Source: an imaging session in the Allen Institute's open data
# Inhibition in visual cortex when a mouse stops working

A quarter of an hour into an hour-long visual task, this mouse quit. It let the next 262 picture changes pass and spent most of that time sitting still. Meanwhile 606 inhibitory neurons in its primary visual cortex were being watched, so the same cells can be compared across work, idleness and a blank screen.

They went on registering the pictures and the ignored changes. What altered was their level of activity. In the idle mouse three quarters of them rose with a twitch of three millimetres, and they were about as active in fidgeting as in running. In the working mouse, the same amount of wheel movement came with half as much activity above baseline. In the still mouse, more interneurons brightened than dimmed when the pictures ended.

## The circuit and the session

Cortical interneurons fall into a few families. Parvalbumin (PV) cells inhibit the bodies of excitatory neurons, and somatostatin (SST) cells inhibit their dendrites. VIP cells mainly inhibit other interneurons, especially SST cells, which inhibit them in return. Layer 1, at the surface, has interneurons of its own.

In this six-month-old male, the calcium indicator jGCaMP8s was targeted to all inhibitory families. The cells lay in one column 400 micrometres wide, in eight planes from 39 to 328 micrometres deep, each imaged 9.5 times a second. Nothing marks which family a cell belongs to, so every such assignment below is a guess. Activity is given as ΔF/F, the percentage rise in fluorescence above a cell's baseline. Some slow comparisons use a cell's plain brightness instead. Both are corrected for background light.

The mouse was at a late stage of training, so its eight natural pictures were presumably familiar. One picture flashed for a quarter of a second every three quarters of a second, and a lick just after it changed earned water. Five minutes of grey screen came before and after the task. A 30-second film, shown ten times, ended the session.

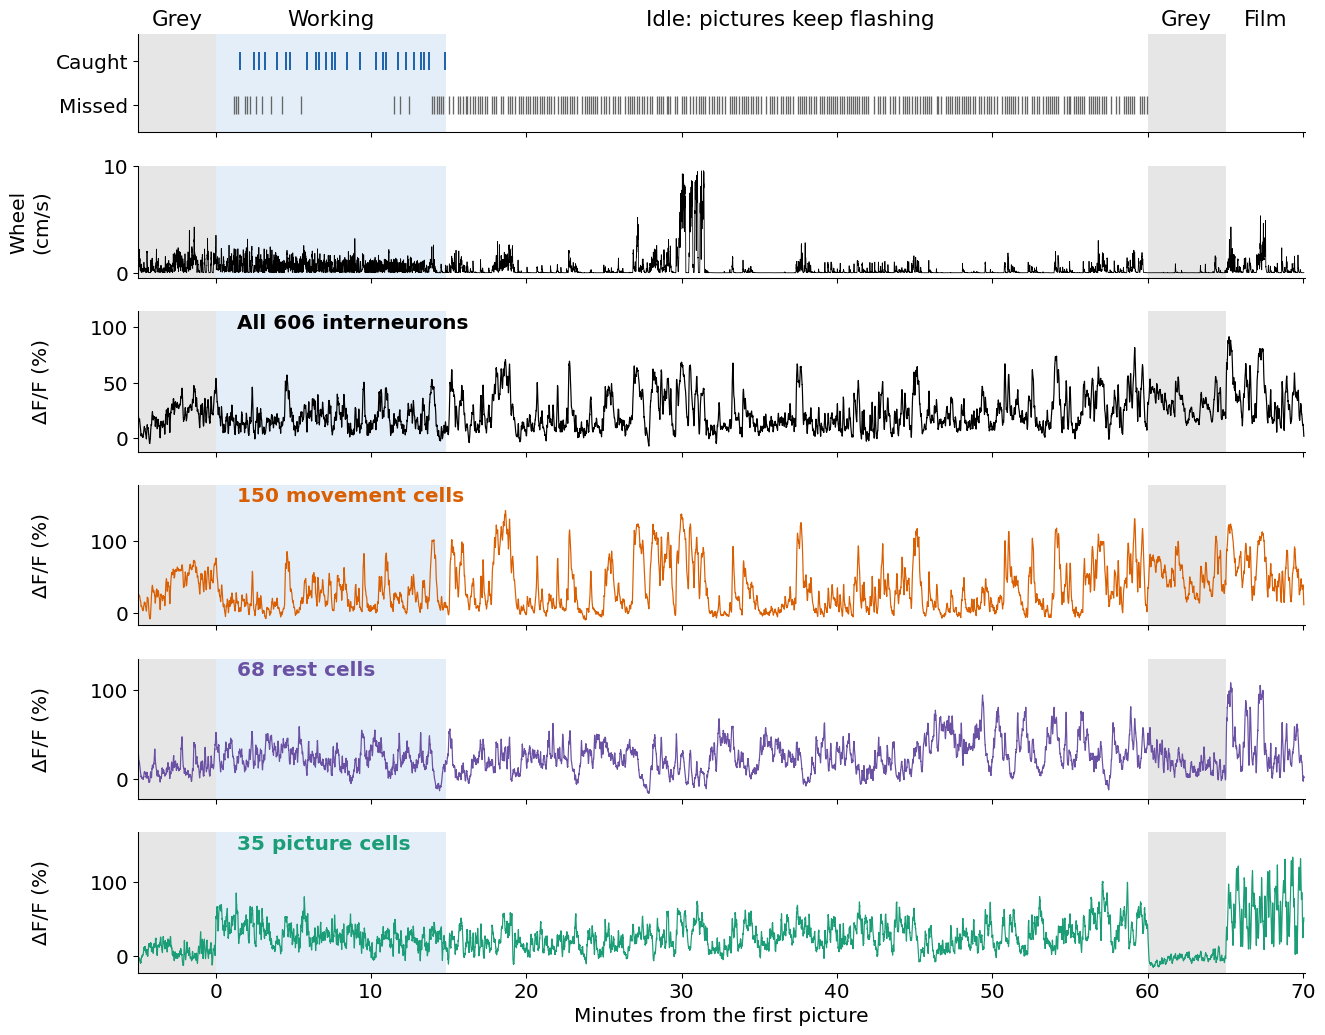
While working (blue band), the mouse caught 25 of 45 changes, or 56%, against a 19% rate of licking at comparable repeats. It was impulsive, spoiling 129 trials with early licks, and it jolted its running wheel with every bout of licking. Its last reward came at 14.8 minutes and its last lick at 17. It ran faster than 5 cm/s for only 51 seconds in the whole session. The three coloured traces show groups of cells introduced below.

## Most of the inhibitory network rises with a twitch

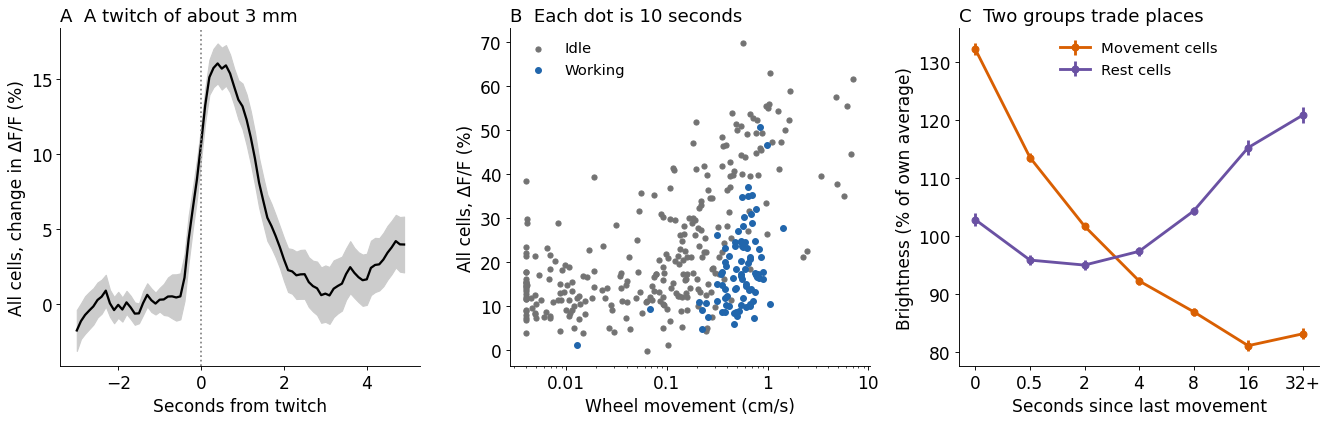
The idle mouse made 34 isolated twitches, each lasting under a second and shifting the wheel by a median of 2.6 mm. The interneurons rose with 33 of them. Their average peaked at 16% ΔF/F about half a second after the twitch began and had mostly subsided by two seconds (panel A). The rise began a third of a second before the wheel jerked, so the twitch probably marks the event rather than triggers it. Some 77% of cells rose more than they did at random still moments, and fewer than 1% fell. A repeated picture, for comparison, swung the resting population by only 4.5%.

The effect levelled off once movement was sustained. The population averaged 14% ΔF/F in stillness, 46% during back-and-forth fidgeting at about 1 cm/s, and 49% during running at 7 cm/s. One shared fluctuation carried 38% of the cells' second-to-second variance, and 96% of cells followed it in the same direction. The wheel's recent history predicted 45% of the variance in average activity in held-out stretches of the idle period.

Shaking of the brain is an unlikely explanation. It should push some cells into focus and others out, whereas these cells brightened almost without exception and stayed bright after the wheel stopped.

The probable cause is a signal that marks the active state without measuring speed. In other work, acetylcholine-releasing axons in visual cortex carry just such an on-or-off locomotion signal (Yogesh and Keller, 2024). Stimulating their source in the basal forebrain activates VIP and layer 1 interneurons (Alitto and Dan, 2013). Acetylcholine was not measured here, and the interneurons could also be following local excitatory cells.

## Two groups trade places as the idle mouse settles

After a movement the interneurons did not all return to one resting level. At one extreme were 150 "movement cells", at least 25% dimmer after long stillness than around movement. At the other were 68 "rest cells", at least 5% brighter. Both groups were picked in the first half of the idle period and followed in the second (panel C).

All the movement cells and 96% of the rest cells kept their preference. After 15 seconds or more of stillness, the typical movement cell was 28% dimmer and the typical rest cell 19% brighter. Across all 606 cells, preferences in the two halves correlated at 0.92. They formed a continuum, so the named groups are its two ends.

The ends kept different time. Movement cells answered a twitch with 20% ΔF/F and lost most of their activity within about five seconds of a movement ending. Rest cells gave a brief 8% blip and then dipped almost as far below their starting level. They were lowest in the first few seconds after movement and then climbed for half a minute. The two group averages were almost uncorrelated (−0.07), so neither simply mirrored the other. Even without background correction the rest cells brightened, by about 5%, while the tissue around them dimmed slightly.

Their liking for rest depended on the setting. During the film they averaged 63% ΔF/F when the mouse moved and 23% when it was still, rising and falling with the movement cells (a correlation of 0.8).

Movement cells made up 37% of interneurons between 159 and 236 micrometres, but only 9% in the top and bottom planes. Rest cells were scattered through the column.

A similar continuum is known from genetically identified interneurons. Most VIP cells prefer running, while PV basket cells and certain neurogliaform and SST types prefer quiet, oscillating states. The preference tracks which acetylcholine receptors each type expresses (Bugeon et al., 2022). The slow climb seen here might reflect an arousal signal wearing off. Whatever its cause, the mix of active interneurons depended on how long the mouse had been still.

## Movement during work came with half the activity

If movement alone set the interneurons' activity, the working period should have been among the most active, because the mouse was rarely still for long. In fact it was fairly quiet (panel B).

In ten-second stretches with matched wheel movement, about 0.6 cm/s, the population averaged 20% ΔF/F during work and 42% during idleness. The wheel was moving half the time in both cases. The difference had the same sign in 83% of cells. It was far larger in the movement cells, which averaged 25% during work and 81% afterwards, and it was absent in the rest cells. Slow drift can explain only part of it. Activity in matched stretches crept from 17% to 24% across the working period, but already reached 39% in the first quarter hour after quitting.

Work did not disconnect the cells from movement. Brief movements lifted the population by about 12 percentage points in either period. But during work the cells started from a lower level: in short pauses they stood at 7%, against 14% in the half hour after quitting. They also gained about half as much from movements lasting four to ten seconds. Drinking produced no extra sustained activity either: about two seconds after a reward the population stood at 15%, as it did after an unrewarded lick.

Other mice perform best at intermediate, steady levels of arousal (Hulsey et al., 2024). One reading is that work held this mouse in such a band, and that afterwards it swung between drowsiness and restlessness. A plainer reading is that bracing to lick and shifting posture are different acts that turn a wheel equally; four in five movements during work came with a lick. With no pupil or face measurements, and only one switch from work to idleness, the session cannot choose between them. Either way, the amount of wheel movement was not enough to predict these cells' activity.

## At rest, each flash sets off three beats

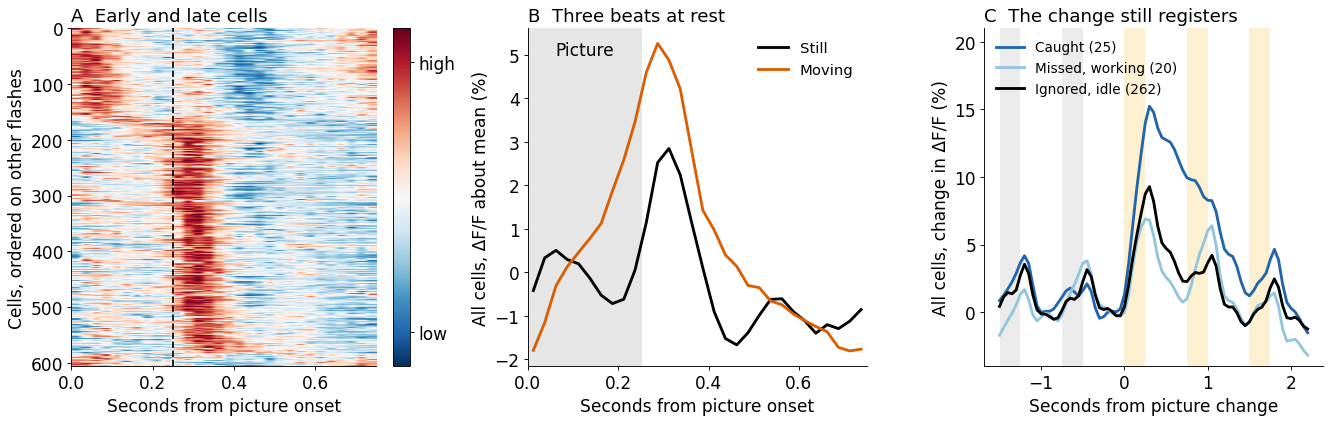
Most interneurons were brightest just after the picture had gone. Some 64% peaked between 0.25 and 0.4 seconds after its onset, while 31% peaked within the first eighth of a second (panel A, where the dashed line marks the picture's end). The early cells climbed through the preceding blank and fell while the picture was still on. They included 66% of the movement cells but only 19% of the others. VIP cells are known to ramp up in this way between familiar pictures (Garrett et al., 2020), which suggests that many movement cells are VIP cells.

In the still mouse the population beat three times per flash, at about 0.06, 0.31 and 0.55 seconds, give or take a few hundredths (panel B). This 4 Hz pattern was locked to the flashes in 78% of cells, and it grew from 0.8% ΔF/F in the top plane to 2.0% in the deepest. The first two beats could be ordinary responses to the picture appearing and disappearing, which alone would produce a 4 Hz component. The case for a rhythm rests on the small third beat, which came when nothing on the screen had changed for 0.3 seconds.

That third beat appeared in 11 of 12 sets of still flashes and in none of 12 sets during movement. Movement merged the beats into one broad wave, halving the 4 Hz component and enlarging the once-per-flash component 2.6-fold.

Familiar stimuli are known to evoke oscillations near 5 Hz in mouse visual cortex (Gao et al., 2021). A quarter-second flash may suit a resting circuit's resonance, with the picture's end arriving just as the first rebound is due. This remains a guess, because only one flash duration was used. The third beat was also missing for three of the eight pictures, and no 4 Hz peak appeared on the grey screen. The surrounding mesh of inhibitory fibres carried the same rhythm. Under the strictest background correction only about half of it remained in cell bodies, and the share of late-peaking cells fell to 49%.

## Ignored changes still reached the interneurons

After the mouse quit, a changed picture still evoked about three times the response of the repeat before it: 7.1% against 2.2% ΔF/F. Just over half the cells responded reliably more to the change, and only one responded less. During work the figures were 9.0% and 1.9%. The decline after quitting was modest and statistically borderline. Panel C shows the time course, with flashes of the new picture shaded yellow.

The change response needed no movement, since it was 6.4% on 138 changes when the wheel stayed still. It was 7.0% in the final quarter hour. On single held-out flashes, the population distinguished a change from a repeat 81% of the time in the idle mouse and 83% in the working one, where chance is 50%.

Once a picture had repeated a few times, the population identified it more than 99% of the time in both periods. This rested on a sustained pattern, just as readable in the blanks between flashes and probably helped by the slow decay of calcium. The typical cell's level differed by 22 percentage points between its best and worst pictures, about as much as between movement and stillness.

One result does favour a link to behaviour. During work, caught changes evoked 11.8% and missed ones only 5.4%. But a catch came with a lick and a jolt of the wheel, and movement alone can add that much. The difference cannot be credited to perception.

The simplest mechanism for the change response is adaptation. Inputs that carry the repeated picture would weaken, and a new picture would arrive through fresher ones, whether or not the animal wants water. Whatever made the mouse quit, this part of its cortex had not lost the signal.

## A small, deeper group follows every flash

Few cells swung strongly with each repeated flash. Only 35 "picture cells", 6% of the total, rose by more than 8% ΔF/F to an average repeat during work. In the idle period they still averaged 13% per flash, ten times the other cells. Just two of them belonged to the movement or rest groups. They rose throughout each picture and decayed throughout each blank.

None of the 77 cells in the top plane was a picture cell, against 15% of those in the deepest plane. Only three lay above 130 micrometres. They were broadly tuned, typically giving at least half their best response to four or five of the eight pictures. Even so, these 35 cells identified a repeating picture 99% of the time, where 35 other cells chosen at random managed 63%. They had no monopoly, since the remaining 571 together also reached 99%.

The film singled out the same cells. Their responses correlated at 0.62 from one showing to the next, against 0.22 for the others. Across all interneurons this reliability rose from 0.14 in the top plane to 0.40 in the deepest, although the two planes were about equally noisy.

The gradient probably reflects nearness to layer 4, where most visual input from the thalamus arrives. SST cells are good candidates for the picture cells. They respond well to large stimuli (Bugeon et al., 2022) and become more active as a stimulus grows familiar, while PV cells become less so (Hayden et al., 2021).

## Pictures and a blank screen favour different interneurons

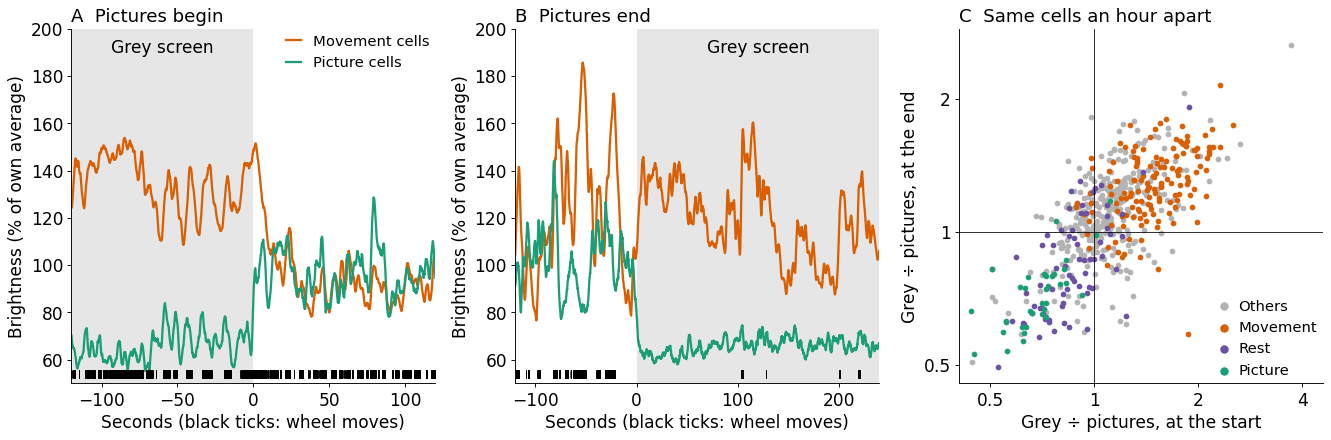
When the flashes ended, the picture cells dropped within about a second and stayed down, typically 28% dimmer (panel B). Many more cells went the other way. Comparing only moments when the mouse was still, 43% of interneurons were at least 15% brighter on grey than in the last ten minutes of pictures, and 20% were correspondingly dimmer. Similar comparisons within the idle period gave 4% and 2% on average. The movement cells were typically 28% brighter on grey, with the wheel motionless, and the rest cells 17% dimmer.

The start of the session showed the same exchange in reverse (panel A). The picture cells switched on at once, while the cells that preferred grey faded over 10 to 15 seconds. Wheel movement was similar on both sides of that transition. Again 43% of cells preferred grey, and 19% preferred pictures. Each cell's preference at the start predicted its preference an hour later, with a correlation of 0.69 (panel C). Steady bleaching or drift would have pushed the two comparisons in opposite directions.

Which cells preferred grey is firmer than how many. Work began with the first picture, and work came with low activity in the movement cells. Set instead against later, idle flashes with matched movement, the opening grey favoured only 21% of cells and the pictures 37%. At the end, pooling moving and still moments narrowed the split to 29% for grey against 23%.

Arousal may also contribute at the end. The movement cells began rising at the last picture change, four seconds before the flashes stopped, and their excess shrank from 42% in the first minute of grey to 18% in the last two. However, the cells' preferences for grey remained nearly as consistent after allowing for their preferences for movement.

Mutual inhibition offers a mechanism. VIP cells are known to be suppressed by high-contrast patterns that drive SST cells (Millman et al., 2020). If the picture cells are SST cells and many movement cells are VIP cells, the pictures would recruit the former and thereby hold down the latter. The slow fade at the start suggests something more gradual too, perhaps the mouse settling into work.

## What this adds up to

In this one mouse, the inhibitory population carried a stable visual signal alongside a more changeable signal of the animal's state. State dominated the average, but in single cells the picture often mattered as much. Picture identity and picture change survived the loss of interest almost intact. Which interneurons were active varied with what was on the screen, whether the mouse was working, and how many seconds had passed since it last stirred. Because many interneurons inhibit one another, and excitatory cells were not recorded, it remains open whether these shifts tightened or loosened the restraint on the rest of the cortex.

